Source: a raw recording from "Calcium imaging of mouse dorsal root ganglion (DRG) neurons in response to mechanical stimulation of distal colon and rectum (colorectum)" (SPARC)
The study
The authors keep mouse colorectum, spinal nerves and T12 to S1 DRGs connected in a warmed Krebs bath, stimulate the colorectum mechanically and then chemically, and image calcium in whole ganglia to find which neurons respond and where they lie.

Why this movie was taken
It is one of many recordings made to survey ganglia, here the L6 DRG of a female mouse (25.9 weeks, saline group). The stimulus, read only from the file name, is probably graded colorectal distension (15 to 60 mmHg); onset times are not recorded. VGLUT2 sensory neurons express GCaMP6f, brighter when calcium rises. Only a small share of a ganglion's neurons serve the colon. Top: widefield fluorescence, reduced in size. Bottom: the same field, aligned, showing each spot's rise over baseline relative to its surroundings (black none, white 4%), lightly smoothed in space and time. It hides field-wide changes; focus shifts, movement or debris can light it up, and rings or crescents are probably dust. 175 frames, one kept in 12, cover about 35 s (timed from this mouse's other recordings), so brief events can be missed. Scale not recorded. The recording may be uneventful.

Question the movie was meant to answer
Do any neurons in this ganglion change their calcium signal during the recording, and if so which, when and for how long?

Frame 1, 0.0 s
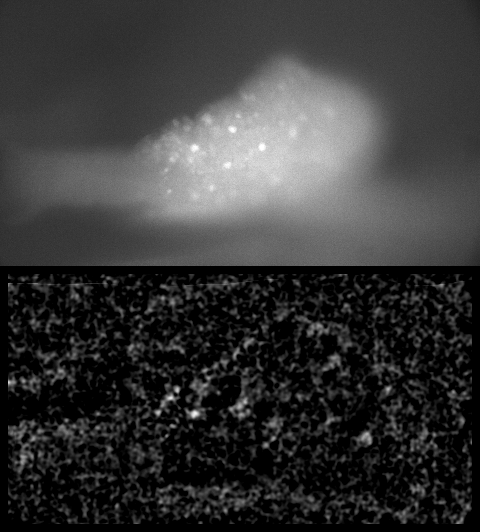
The L6 ganglion is a cluster of sensory neuron cell bodies. Each gives off an axon that splits, one branch running out to peripheral tissue and the other into the spinal cord. At colonic endings, stretch is thought to open mechanosensitive channels and trigger spikes. Spikes that reach the soma open voltage-gated calcium channels, and GCaMP6f brightens; pumps and buffers then clear the calcium over a second or so, so repeated firing should sum into a longer signal. The recording asks which somata respond, probably to graded distension. Only a few should, since most L6 neurons serve other targets.

At the start the ganglion looks largely quiet. Dozens of round somata stand out toward the tapering end, where a nerve or root joins, while the far end blurs, probably because its cells lie deeper or out of focus. A few somata are much brighter, which could mean higher resting calcium or simply more GCaMP6f, so brightness alone does not show firing. One of these bright cells and a short row near the adjacent margin sit slightly above baseline, by at most a few percent. That could be the tail of spontaneous activity, but small movement or focus drift at bright cells would look the same; later frames must decide.

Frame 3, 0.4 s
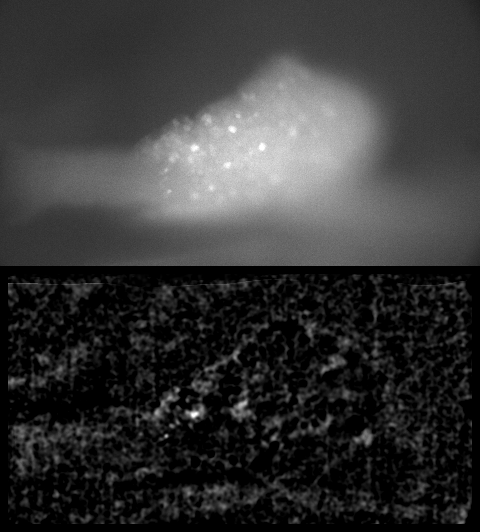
No neuron clearly begins to respond in this interval. The bright soma that started slightly above baseline stays there, neither climbing as it would if spikes were adding calcium nor clearly fading as pumps cleared it. At 0.4 s, the interval is too short to exclude a slow calcium tail, since clearance from a DRG soma probably takes longer.

The row of cells near the margin now looks less like activity: its faint signal extends as a thin band along the ganglion's edge, following the tissue boundary rather than separate round somata. Sensory neurons serving different targets have little reason to fire together along an edge, so a slight shift or tilt of the ganglion since the baseline is the likelier cause. The same shift could account for the bright soma, whose steep brightness edges would turn a small displacement into an apparent rise. The other bright somata show no comparable rise.

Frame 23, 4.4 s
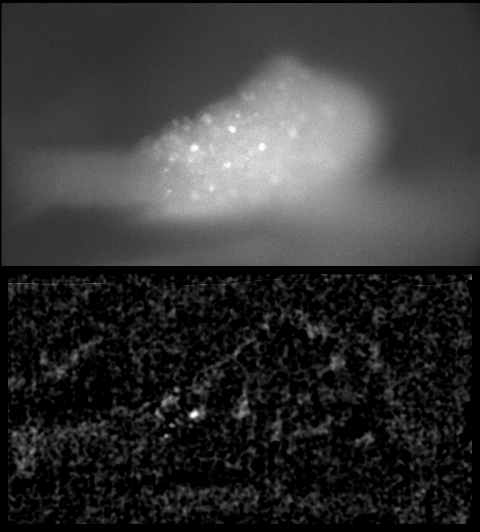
One neuron in the marginal row may fire briefly, while no other neuron clearly begins to respond. A small spot there appears at about 1.6 s, peaks near 2.0 s and has mostly faded by 2.6 s. Calcium that enters with a few spikes and is pumped out within about a second would behave this way. The ganglion holds still until 4.2 s, so displacement is an unlikely cause, but the cell is dim and lies on the tissue edge, so confidence is low.

One bright soma near the tapering end holds its small rise for the whole interval. The tail of a burst before the recording should have cleared by now. Steady low-rate firing could balance entry against clearance and hold such a plateau, but so could a fixed offset in position or focus. The rise is compact and roughly fills the soma, which weakens the idea of a sideways shift, though not of a focus change. At 4.4 s the ganglion makes its first shift, by a little under half a soma's width. Whether distension tugs it through its nerves is not yet clear.

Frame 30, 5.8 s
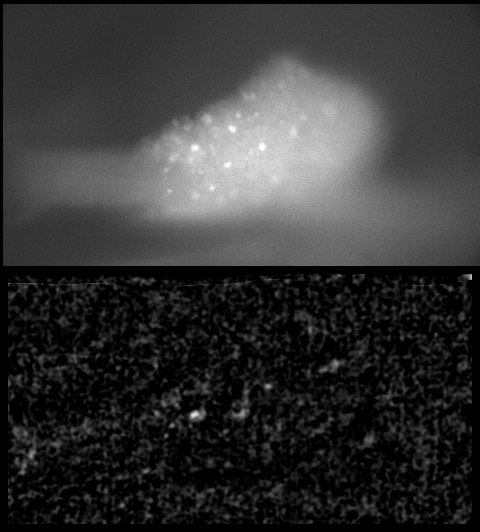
One neuron in the middle of the ganglion may be starting to respond. A compact, soma-sized spot, not above the noise until about 5.2 s, strengthens through 5.8 s, while neighbouring tissue does not rise with it. That local, stepwise climb is what GCaMP6f would show if a few spikes were adding calcium faster than pumps remove it. The rise is only a percent or two, and no distinct cell body is resolved there, so it could be a dim or deeper neuron, or debris; whether it keeps climbing or decays should decide. It begins a little under a second after the ganglion's first shift, so a shared cause such as distension is possible but unproven.

Meanwhile the signals near the tapering end follow the shift. As the ganglion creeps by about half a soma's width from 4.4 s, the band along the margin and the small cells beside it fade, and the bright soma loses about a quarter of its rise, mostly within the first 0.6 s. A loss shared between edge tissue and a soma favours displacement over calcium clearance. The crescent beside the soma is probably dust.

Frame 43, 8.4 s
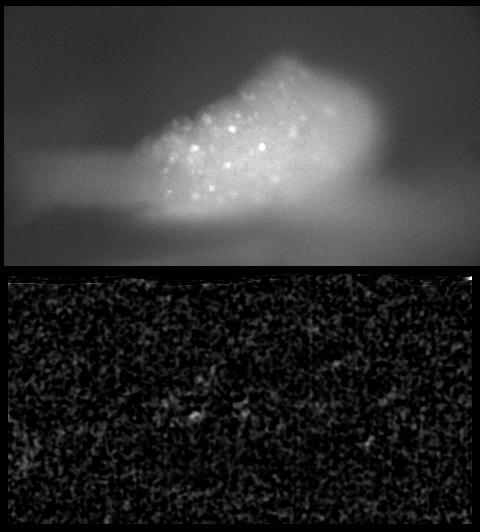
Up to three neurons show brief calcium transients in this interval. The mid-ganglion cell is strongest at 5.8 to 6.0 s, has more than halved by 6.4 s and is lost in the noise by about 7.4 s, fading in place. A decline over about a second is what pumps and buffers would produce after a few spikes, which makes this candidate more convincing than debris.

A second spot, between two of the raised signals near the tapering end, appears at 6.4 s, peaks at 6.6 s and halves by 7.2 s. This fast rise and slower fall is the usual course of a GCaMP6f transient, so another cell probably fires briefly. It is seen only once and lies between displacement signals, so confidence is low.

The marginal site that brightened near 2.0 s rises again from 7.0 s in two steps, peaks near 7.8 s and is falling at 8.4 s. Recurrence at one spot suggests a cell firing two short bursts, although the tissue edge is easily disturbed.

The bright soma near the tapering end keeps losing its rise as the ganglion creeps further from its starting position, so displacement explains it best.

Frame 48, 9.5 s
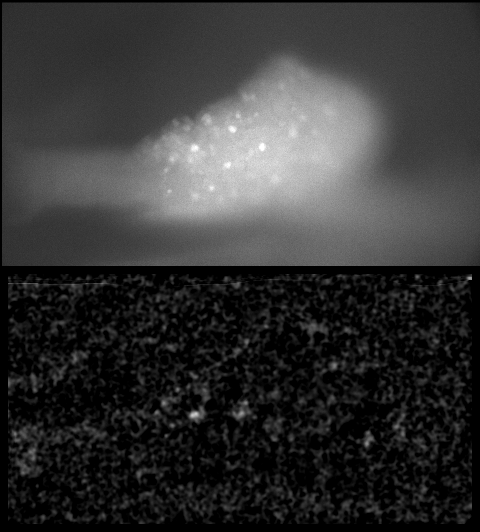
No new neuron responds, and the marginal signal completes its decline by about 9.0 s, roughly a second after its peak, as expected of calcium clearance. The main event is mechanical: between 9.3 and 9.5 s the ganglion jumps back toward its starting position by a little over half a soma's width. The bright soma near the tapering end strengthens at the same moment, together with marginal cells and diffuse patches along the nerve or root, and some small somata change in sharpness. A burst could brighten one soma within 0.2 s, but firing in one neuron would not produce all of this, so displacement and a focus change are the likelier cause.

The ganglion has been displaced from 4.4 to about 9.4 s, or 5 s. In recordings of this kind the colorectum is distended in steps of 15, 30, 45 and 60 mmHg lasting 5 s each (PMC6513768). The first step may therefore have tugged the ganglion through its attached nerves and just ended. That is an inference from the duration; bath flow or handling is not excluded.

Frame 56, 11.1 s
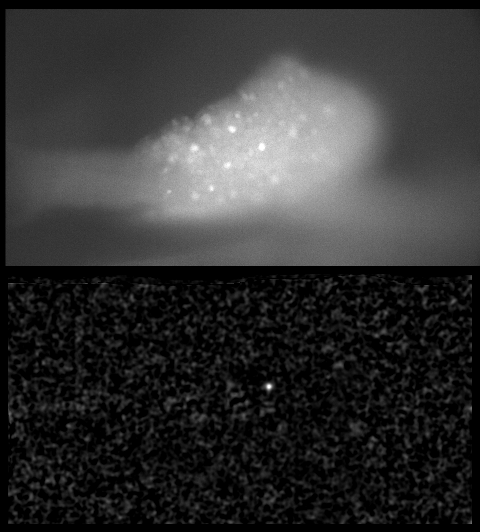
The neuron in the middle of the ganglion fires again, and much more strongly. The compact signal returns by 10.1 s at the same spot that brightened near 5.8 s, reaches the top of the scale, about 4%, within 0.4 s and stays near there through 11.1 s. Calcium entering with repeated spikes would rise this fast, then hold while entry kept pace with clearance. A second, stronger event at one spot makes a cell likelier than passing debris, although no distinct soma is resolved there and debris stuck to the tissue remains possible.

The rise starts while the ganglion holds nearly still. Only from about 10.8 s does the tissue move, by roughly a soma's width by 11.1 s, and the spot moves with it, so displacement or dust in the optics cannot have created the signal. If this second shift marks another distension step, the cell began more than half a second before it, so the step did not trigger this discharge.

The bright soma near the tapering end loses its rise by 11.1 s, together with the marginal cells and the nerve or root patches. That shared loss makes displacement or focus offset the likelier explanation for its plateau than steady firing.

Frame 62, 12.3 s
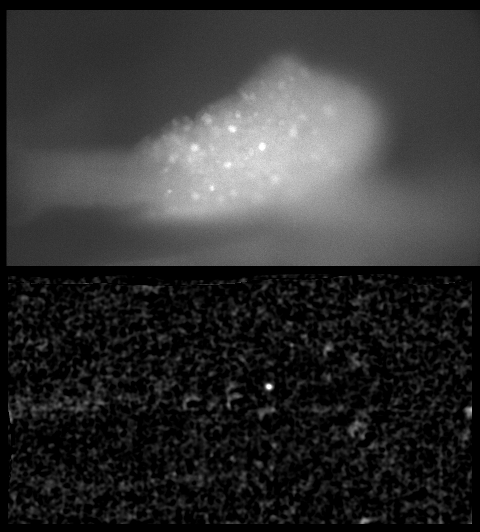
The neuron in the middle of the ganglion probably continues to fire, although adherent debris is still possible. Its compact signal has now lasted about 2 s. It shows no decay and looks slightly stronger and fuller by 12.3 s, although it is at or near the display ceiling, so its true peak cannot be read. A single brief burst should already be fading as pumps and buffers remove calcium, so this course fits repeated spikes keeping entry level with clearance or ahead of it. Such sustained discharge would suit a slowly adapting afferent held under stretch, but neither the stimulus nor this cell's target is known.

No second neuron clearly joins. Faint arcs near other bright somata, a band along the nerve or root and diffuse patches toward the blurred end appear together around 11.3 s, then mostly persist. Their shapes and shared onset suggest movement, focus change or dust rather than recruitment. The candidate's rise came before them and stays compact, so that disturbance alone explains it poorly.

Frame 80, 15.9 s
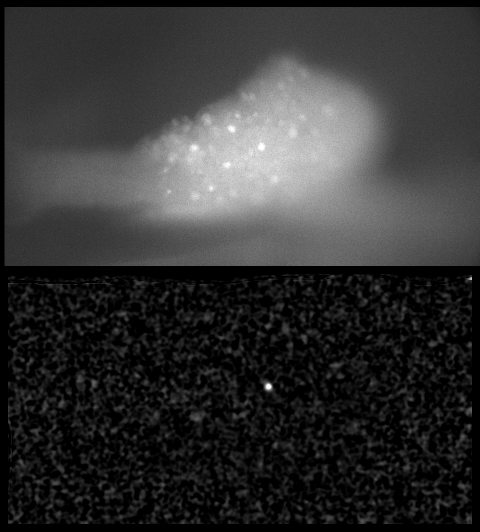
The neuron in the middle of the ganglion still shows a raised signal, now for about 5.5 s, with no visible decay. Calcium from one brief burst should have been largely cleared by now, so it is probably still firing, with spike-driven entry matching removal. The unprocessed fluorescence of this spot stays about 5 to 6% above baseline relative to its surroundings, so a marked adaptation of its calcium level is not hidden by the display ceiling.

The arcs, nerve or root band and diffuse patches persist through 15.3 s, then vanish by 15.9 s as the ganglion starts to shift back, confirming displacement rather than recruitment. The neuron's signal survives that shift at the same place in the tissue. Adherent debris remains possible, and a gradual decline without movement would favour firing further. The ganglion has been displaced for about 5 s, as in the first shift, which fits a second distension step that has just ended, though no stimulus marker confirms it. No second neuron responds.

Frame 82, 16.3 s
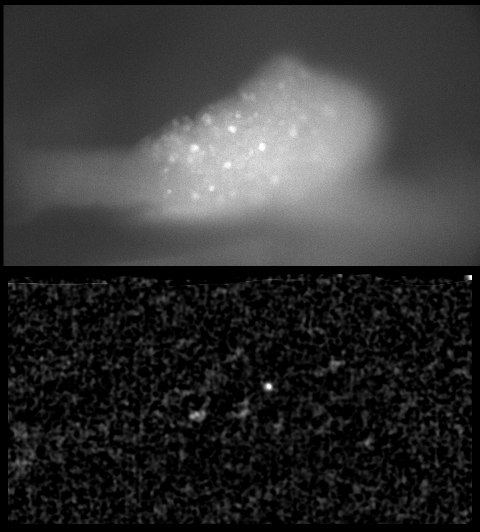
No new neuron is recruited in this interval; the ganglion completes its return to a smaller offset. By 16.1 s faint arcs and the rise at one bright soma near the tapering end come back, with weak patches on the nerve or root and toward the blurred end, and they hold through 16.3 s. Several dim somata near the blurred end lose definition at the same time, so a tilt or focus change probably accompanies the shift. Spikes in unrelated afferents would not produce partial arcs and nerve patches together, or make them vanish and reappear within a second.

The neuron in the middle of the ganglion keeps its compact signal, now for about 6 s, at most slightly lower than before the shift. If a distension step has just ended, this cell does not stop with it, which fits its start before the step and argues against simple drive by pressure. Its survival through disturbances that switch the arcs on and off fits sustained calcium entry from repeated firing, though adherent debris is not ruled out.

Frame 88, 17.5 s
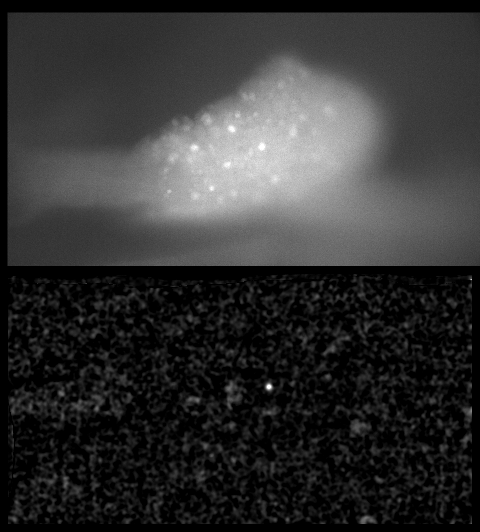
The neuron in the middle of the ganglion keeps its raised signal, now for about 7 s, and no second neuron joins it. Spikes are probably still bringing in calcium about as fast as pumps remove it. Its spot looks slightly tighter by 17.5 s, but its level is nearly unchanged, so this is not yet a clear decay; sharper focus would do the same.

The ganglion itself moves again, by roughly a soma's width between 17.3 and 17.5 s, and dim somata near the blurred end become clearer. The rise at the bright soma and the signals beside it hold until 17.3 s and are nearly lost by 17.5 s, while a faint band appears along the nerve or root. This exchange follows the movement, not any cell's calcium. It is the third outward shift; the last two began about 6.6 s apart, a spacing that would suit stepped distension, though this remains an inference. The neuron stays fixed to the tissue, which still cannot separate firing from adherent debris.

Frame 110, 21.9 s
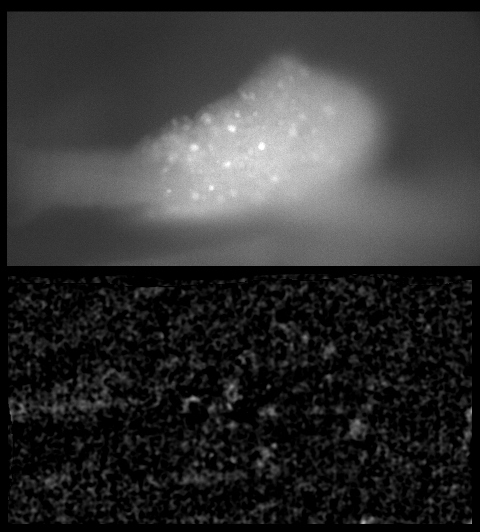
The neuron in the middle of the ganglion lets its calcium fall, and a second neuron starts to respond below it. The first cell's signal is still strong at 18.9 s, clearly weaker by 19.7 s, small by 20.9 s and nearly lost by 21.9 s, fading in place. This is the gradual decline expected when firing slows or stops and pumps outpace entry; mitochondria releasing stored calcium may slow it. The ganglion barely moves over these seconds, so displacement does not explain it. The response lasted about 11 s.

In the lower part of the ganglion, several soma widths away, a broader patch emerges at about 19.7 s, peaks near 20.7 s at just under 2%, dips at 21.3 s and rises again by 21.9 s. Its changes occur with the tissue still, so they probably report weak, intermittent firing in a second, perhaps deeper cell. If the third shift marks a higher pressure step, this cell joins about 2 s into it.

The marginal site also brightens from about 20.5 to 21.1 s, its third brief event at one place, which supports a sporadically firing cell there. The arcs and nerve or root band persist unchanged and remain displacement.

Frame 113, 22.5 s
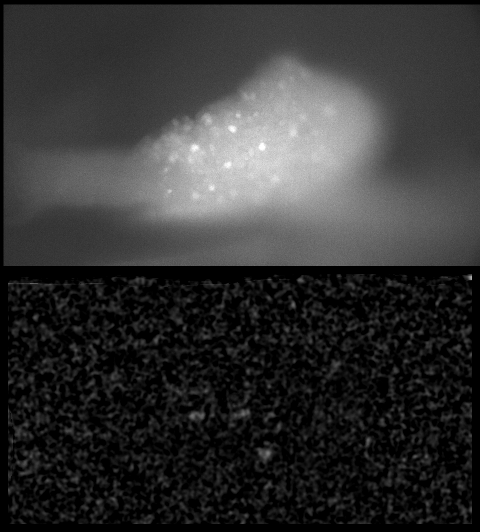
The neuron in the lower part of the ganglion probably keeps firing weakly, and its signal now passes a movement test. Between 22.3 and 22.5 s the ganglion shifts back by roughly a soma's width. The arcs, nerve or root band and patches still present at 22.1 s weaken and are mostly gone by 22.5 s, but the lower patch stays at the same place in the tissue at about 1.5%, and looks more compact. Spikes that go on adding calcium would do this, whereas displaced edges should vanish with the others. The signal is small and no soma is resolved there, so this rests on its persistence.

The mid-ganglion neuron does not visibly recover, so it probably stays quiet or fires too slowly for GCaMP6f to register.

Beside one bright soma near the tapering end, the faint rise ends up on the opposite side, where the signal had been dark. A soma that fills with calcium should brighten as a whole, so this switch is the mark of displacement. The ganglion was displaced for about 5 s, matching the earlier shifts and the idea of a third distension step that has now ended.

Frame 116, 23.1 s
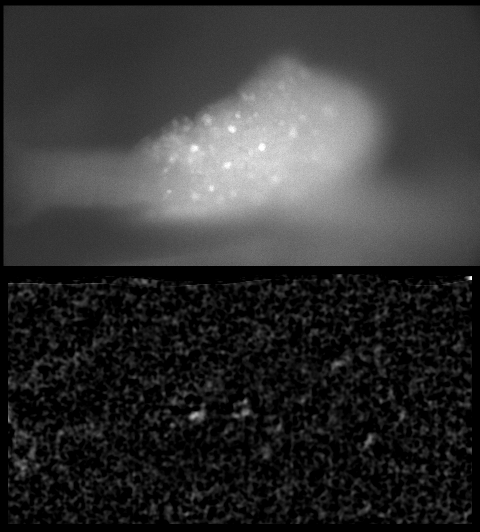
The neuron in the lower part of the ganglion lets its calcium fall. Its weak patch is strongest at about 22.7 s and has dropped by nearly half at 23.1 s, while the ganglion holds still in its new position. A decline in place, unlike the other signals, fits pumps clearing calcium after spikes slow or stop. If the shift at 22.4 s marks the end of a distension step, the fall follows it by a few tenths of a second, which would suit a stretch-driven afferent; both points are inference.

The other changes are displacement. From 22.7 s the small rises beside two bright somata near the tapering end strengthen together, and a patch appears along the nerve or root. The rise beside one bright soma lies below a dark oval instead of filling a round cell body, and its neighbour's rise is offset in a similar direction. Calcium entering through somatic channels should light each whole cell, so displaced bright edges explain this better than two afferents firing together. The mid-ganglion neuron shows no renewed calcium rise.

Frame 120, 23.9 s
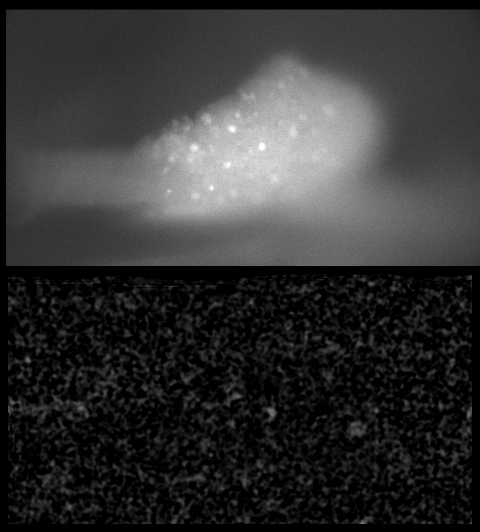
No neuron shows a convincing new calcium response in this interval, and the lower neuron's signal is lost in the noise by about 23.5 s, completing its decline. The paired rises beside two bright somata near the tapering end prove to be displacement. They hold from 23.1 s to 23.5 s, dim by 23.7 s and are gone together at 23.9 s, just as the ganglion shifts outward again by a little over half a soma's width. Pumps and buffers should not empty two somata of calcium this abruptly and in step, which supports the earlier reading.

The shift brings different weak signals at 23.9 s: a small one at the edge of another bright soma, a band along the nerve or root, and a rounder, soma-sized patch toward the blurred end. The patch could be a deep neuron beginning to fire, but its appearance with the movement makes a changed position or focus likelier. Only persistence through further movement, followed by a gradual decay, would make it a candidate. The mid-ganglion neuron shows no clear renewed calcium rise.

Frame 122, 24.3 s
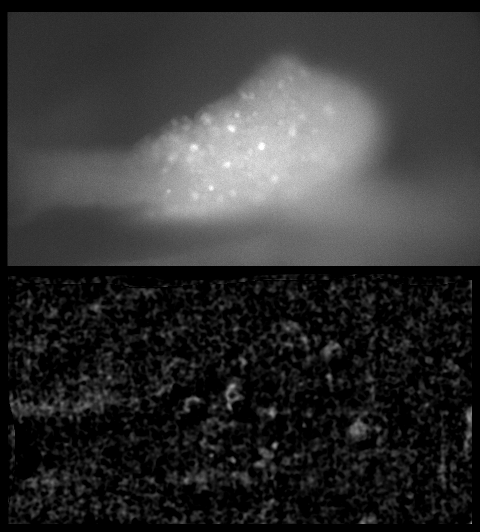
The neuron in the lower part of the ganglion probably starts to fire again. Its signal, at baseline at 23.9 s, is just visible at 24.1 s and has doubled by 24.3 s, to a little over 1%. It starts as the ganglion completes a fourth outward shift, so displacement could contribute. Yet in the previous shift the tissue reached nearly the same offset and this spot stayed dark for 2 s, so renewed calcium entry is the better explanation. If the shift marks a new distension step, the cell now responds almost at once.

Elsewhere, signals follow the movement. By 24.1 s an arc caps one bright soma near the tapering end and a broken ring with a dark centre appears at another, while the nerve or root band broadens and patches rise. GCaMP6f is largely kept out of the nucleus, so a firing soma could in principle brighten as a ring. Yet unrelated afferents should not switch on together with nerve tissue, so displacement or defocus, moving light from each bright core to its rim, explains this better.

The soma-sized patch toward the blurred end strengthens with the arcs, so it is only a weak candidate. The mid-ganglion neuron shows no clear renewed response.

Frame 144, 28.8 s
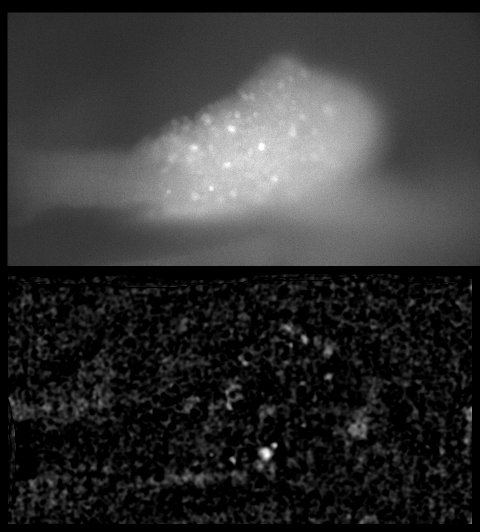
The neuron in the lower part of the ganglion fires in a sustained way, its strongest response so far. The signal that had started by 24.3 s becomes a compact, soma-sized rise near the display ceiling by about 25.1 s and stays there through 28.8 s. Calcium from a single brief burst should have fallen visibly over those 3.7 s, so repeated spikes probably keep entry level with clearance.

The arcs, nerve or root band and blurred-end patch were present before this rise and change much less, and the same tissue offset earlier left this spot dark, so displacement explains it poorly. If the shift at 23.9 s marks the highest pressure step, the cell would behave like a high-threshold stretch-sensitive afferent, but the pressures are not recorded.

This is not the mid-ganglion cell, which lies about eight soma widths away and shows its own weak rise of 1 to 2% between about 25.2 and 27.6 s, then fades in place while the ganglion is still. Two cells are therefore active together here, one strongly and one weakly. No distinct soma is resolved at either spot. The blurred-end patch varies without a clear decay and fits better with tissue coming into focus.

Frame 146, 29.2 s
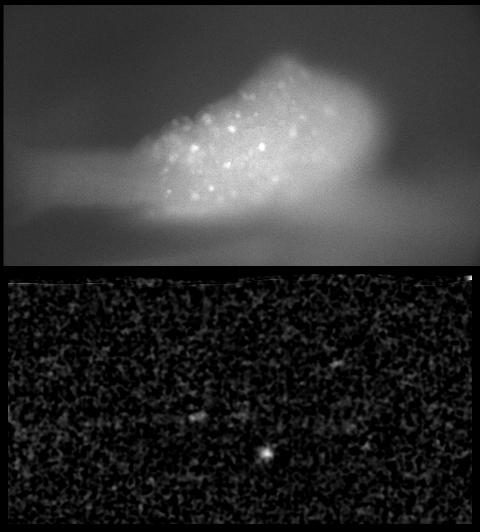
The neuron in the lower part of the ganglion probably keeps firing or has only just stopped, and its signal passes a second movement test. Between 28.8 and 29.2 s the ganglion shifts back by about a soma's width, while the arcs, the nerve or root band and the blurred-end patch fade together and are essentially gone. This cell's compact rise stays in place, as expected if calcium rather than displacement creates it. Debris stuck to the tissue would also survive the shift.

Its signal is about a seventh lower by 29.2 s, starting as the ganglion moves back. Calcium may be starting to fall, but a focus change at the same moment could do this too; a further decline with the tissue still would favour slowing discharge. The ganglion has again been displaced for about 5 s, the fourth time, which matches the four 5 s pressure steps used in this kind of preparation (PMC6513768). The cell's dimming at this moment would then fit the end of stretch.

The blurred-end patch vanishes with the movement signals, so it is no longer a candidate neuron. A small elongated rise at a bright soma near the tapering end appears only with the shift, so it too is probably displacement.

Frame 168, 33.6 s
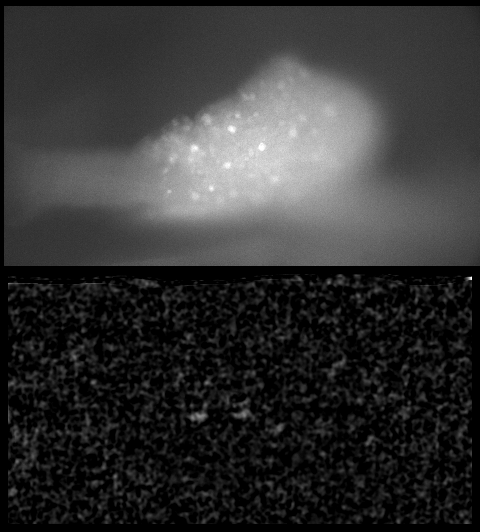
The neuron in the lower part of the ganglion lets its calcium fall, which makes its response more convincing. Its compact signal halves about 1.2 s after the ganglion starts back, is barely above noise at 30.6 s and is lost by about 31 s, fading in place. The tissue holds still from 29.2 s, so displacement explains the loss poorly. Firing has probably stopped or slowed enough for pumps to outpace entry. If the ganglion's return marks the end of the last distension step, this cell stopped with the stretch. Detaching debris is not excluded.

The mid-ganglion neuron fires weakly once more. Its spot rises from about 29.4 s, peaks near 2% at 30.6 s and is gone by about 31.6 s, again at its original place and with the tissue still. The event comes after the supposed last step, so it looks spontaneous, or driven by something other than pressure, such as contraction of the gut wall; that is a guess.

Small elongated rises near the tapering end hold roughly steady, as expected of a fixed tissue offset. No other neuron joins.

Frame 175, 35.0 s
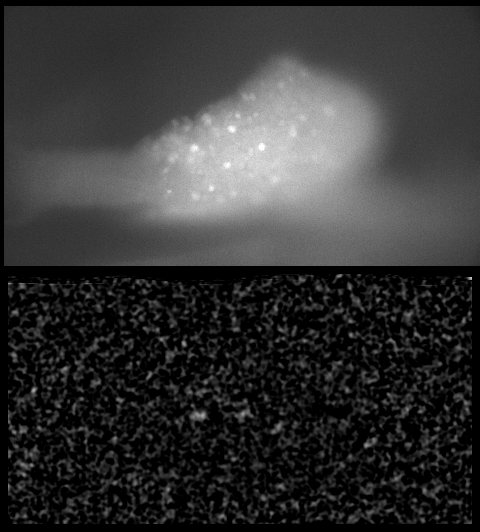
No neuron starts a new response, and the recording ends with the ganglion quiet. Both responding neurons stay near baseline, so their firing has probably stopped or become too slow for GCaMP6f to register. Two small rises near the tapering end hold almost unchanged to 35.0 s, so a fixed offset of the tissue still explains them better than steady discharge. The stronger grain at 35.0 s also covers the empty bath, so it is noise rather than calcium.

Over the whole movie, two separate cells are probable responders. The mid-ganglion neuron fires weakly near 5.8 s, strongly from 10.1 s to about 19 s, then weakly near 26.5 and 30.6 s. The lower neuron fires weakly from 19.7 to 23 s and strongly from 24.1 to 29 s. Two further sites, one at the margin and one near the tapering end, show only brief transients and are weaker candidates. Four 5 s displacements of the ganglion suggest four distension steps. The lower neuron's activity follows the last two, as a high-threshold colonic afferent's would, whereas the mid-ganglion neuron's timing does not follow the steps and could be spontaneous.

